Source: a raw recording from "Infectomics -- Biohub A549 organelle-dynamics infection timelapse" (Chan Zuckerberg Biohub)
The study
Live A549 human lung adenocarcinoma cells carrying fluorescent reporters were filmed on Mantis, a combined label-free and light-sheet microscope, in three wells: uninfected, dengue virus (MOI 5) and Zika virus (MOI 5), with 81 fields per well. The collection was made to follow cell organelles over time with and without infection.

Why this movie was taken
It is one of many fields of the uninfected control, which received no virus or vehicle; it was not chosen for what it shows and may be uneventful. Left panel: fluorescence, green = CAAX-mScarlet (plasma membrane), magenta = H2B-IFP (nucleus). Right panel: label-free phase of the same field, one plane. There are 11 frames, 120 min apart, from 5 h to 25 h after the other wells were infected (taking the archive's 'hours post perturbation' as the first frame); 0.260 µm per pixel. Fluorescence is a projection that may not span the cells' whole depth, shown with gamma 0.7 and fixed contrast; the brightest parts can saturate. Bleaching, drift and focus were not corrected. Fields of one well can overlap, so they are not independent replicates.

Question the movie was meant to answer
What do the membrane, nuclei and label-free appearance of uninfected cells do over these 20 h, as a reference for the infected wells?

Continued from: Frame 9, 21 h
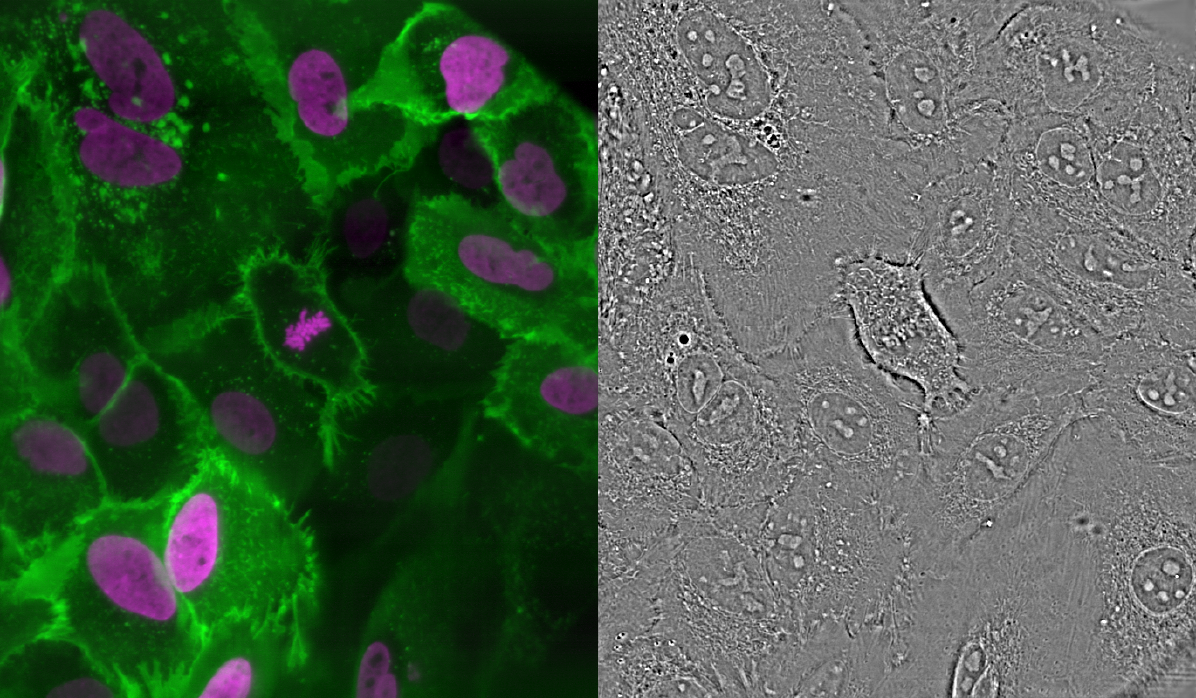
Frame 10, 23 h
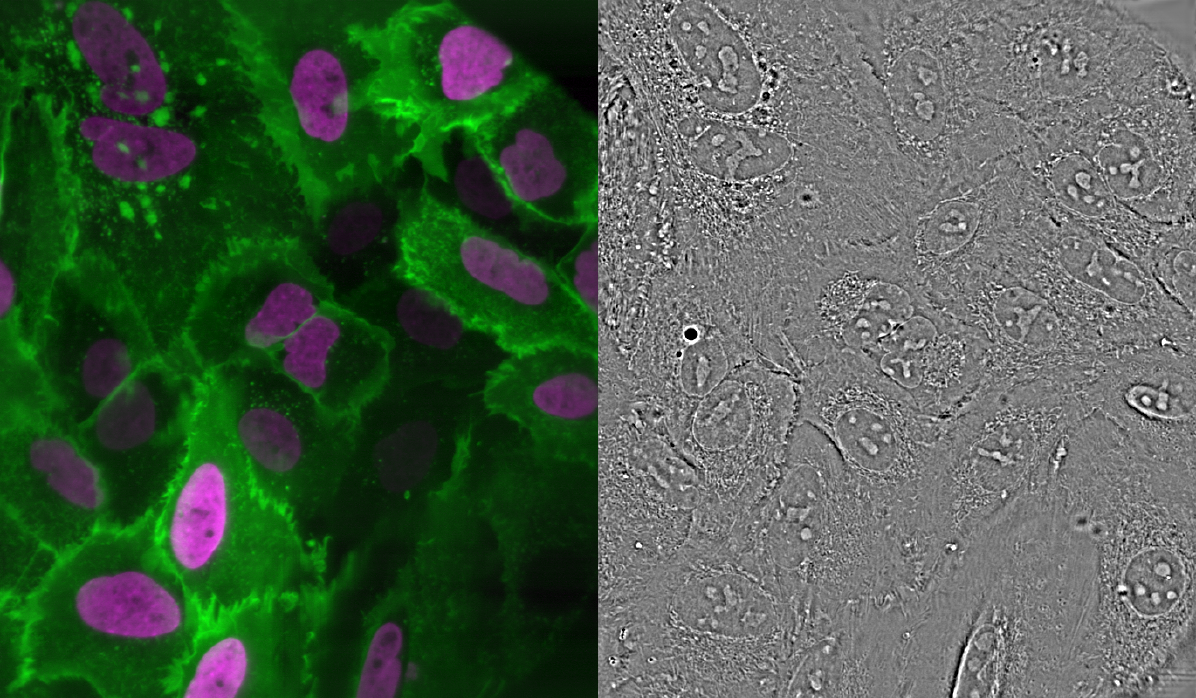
The central cell has divided, the best-supported division in the film. Two nuclei of matching H2B level now flank the site of the 21 h chromosome band, displaced across it along the cell's former long axis, as the lengthwise spindle predicted. A thin CAAX line separates them, probably the new membrane boundary made by cytokinesis. Phase again shows nucleoli, so rDNA transcription has probably resumed. Their H2B is still textured and their outlines lobed, which fits recently re-formed nuclei still expanding in early G1. The daughters have already flattened and spread ruffled margins, some probably along the old retraction-fibre anchors. Their membrane-separated nuclei resemble the compact, membrane-rich pair of 5 h, which suggests that those too were recent sisters. That older pair is now being parted, as a cell with very dim H2B has pushed in between the two.

The brightest-H2B cell has extended a tapered process up between its neighbours, and its nucleus has separated from the adjacent one, which has turned, so that abutment was transient. CAAX puncta beside the large paired nuclei persist, and no new death is evident.

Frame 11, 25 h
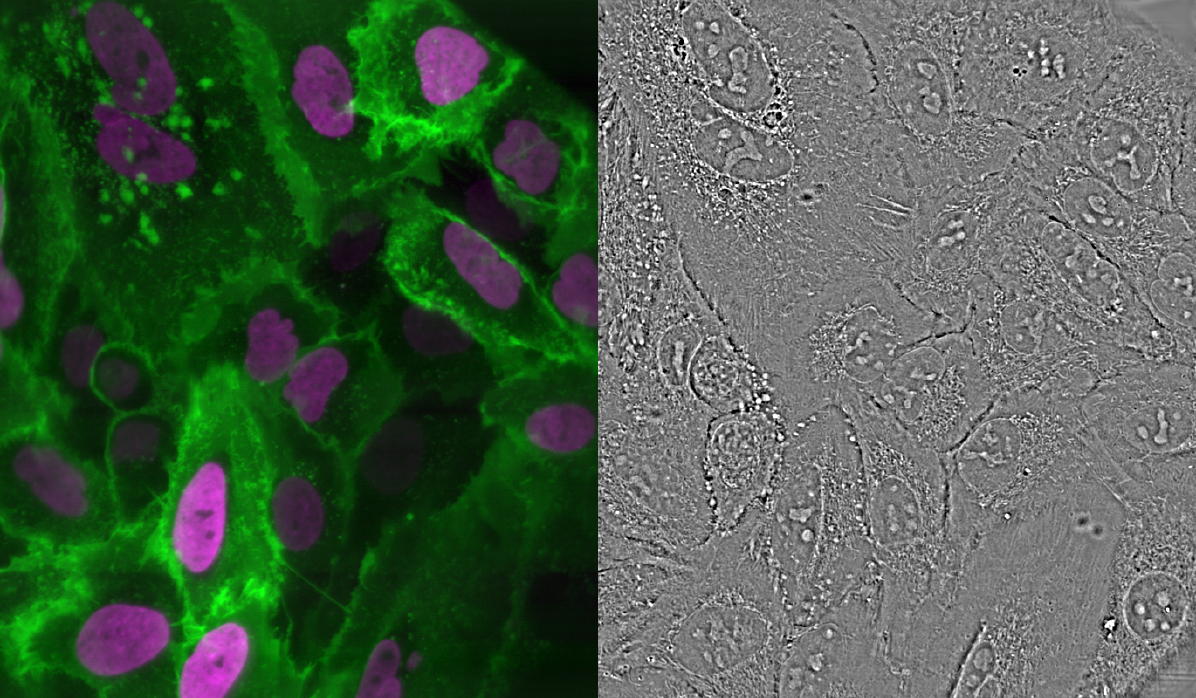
One cell of the pair that held droplets at 5 h has probably just divided. Its single large, dim nucleus at 23 h (about 210 µm²) is replaced by two small, similarly dim nuclei (about 70 and 100 µm²) in adjoining compact cells, each with a smooth, CAAX-marked outline; one dents its neighbour's nucleus. Both look granular in phase, without clear nucleoli, which fits late telophase or very early G1, before nuclear expansion and respreading. Bright beads along their free margins may be small blebs or retraction-fibre remnants. Death is less likely because the chromatin is not fragmented and the nuclei appeared as a pair. The neighbour across the old CAAX contact remains undivided, so if those two were sisters, their cycles have drifted apart.

The central daughters' nuclei have separated slightly and remain lobed, with one more deeply furrowed, so their shape has not yet relaxed. The brightest-H2B cell has broadened its upward protrusion and narrowed behind, where a long CAAX-marked fibre probably remains anchored. CAAX puncta around the paired nuclei look larger and more clustered, though not more numerous.

Without virus, then, this layer divides repeatedly, migrates, accumulates vesicles and carries misshapen nuclei, with no clear new death seen.

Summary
These uninfected A549 cells form an adherent layer that crawls, remodels its contacts and divides. CAAX marks actin-driven ruffles and retraction fibres, and H2B follows chromatin as it condenses and re-forms. Probable mitoses appear at 7, 11 and 17 h, each followed within one frame by interphase nuclei nearby, though lineage is uncertain. Two further divisions probably fell wholly between frames: one central cell by 9 h, and a second very dim cell by 13 h, when two very dim nuclei had become four smaller ones. The clearest division is central: at 21 h chromosomes lie packed across the cell's long axis, and by 23 h two flattened daughters flank that site. Another cell probably divided by 25 h. Between divisions, cells moved past neighbours, left stretched tails and then lost them (the long strand of 11 h was gone by 13 h), and several deformed nuclei recovered between 15 and 17 h. CAAX puncta beside the large paired nuclei grew from fine dots at 5 h to large clusters, mostly by 13 h. The only probable dead cells or remains were already present at 5 h.

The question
The movie answers partly. Plasma membranes stay continuous but keep changing shape through ruffling and retraction, and puncta can enlarge without virus (5, 9, 13, 25 h). Nuclei mostly keep smooth chromatin and nucleoli, yet bend, notch, re-lobe and cycle through mitosis (11, 15, 21, 25 h). H2B signal falls by about a third across the field between 5 and 9 h, probably from bleaching, so dimming is not a chromatin response. In phase, mitotic and probable newborn cells become granular or high-contrast (11, 21, 25 h), and the droplets prominent at 5 h are largely gone by 11 h. Rounding, lobed nuclei or vesicles alone therefore do not indicate infection. One mobile field at two-hour intervals cannot give division or death rates, cells leave view, and no infected well is shown here.

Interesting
1. The large paired nuclei, with no evident CAAX boundary between them at 21 or 25 h, never divided while puncta enlarged around them. This may be a binucleate, perhaps senescent cell accumulating lysosomal mScarlet (low confidence). Uptake of material from the dead body that sat over it at 7 h is at least as likely, because the larger clusters appeared by 9 h, as that body left. Test with LAMP1, senescence-associated β-galactosidase and EdU, and by labelling dead cells before adding them.

2. The chromatin fragment beside the multilobed nucleus can be followed in every frame from 5 to 25 h, so a micronucleus can last 20 h without visible harm to its cell (moderate to high confidence). In HeLa cells most micronuclei likewise persisted (PMC7502055). Whether it alters antiviral readiness is open, since micronuclei were reported to be weak inducers of cGAS/STING (PMC10837050). Test with lamin B1, cGAS and γH2AX.

3. The nuclei of the membrane-rich pair enlarged from about 140 µm² each at 5 h to about 230–250 µm² at 25 h in projection, while one stayed deeply lobed. Nuclear growth after division may thus continue for most of a day without smoothing the outline (moderate confidence for growth; their division was not seen, and flattening could contribute). Test with three-dimensional nuclear volume, a PCNA cycle reporter and lamin A imaging.

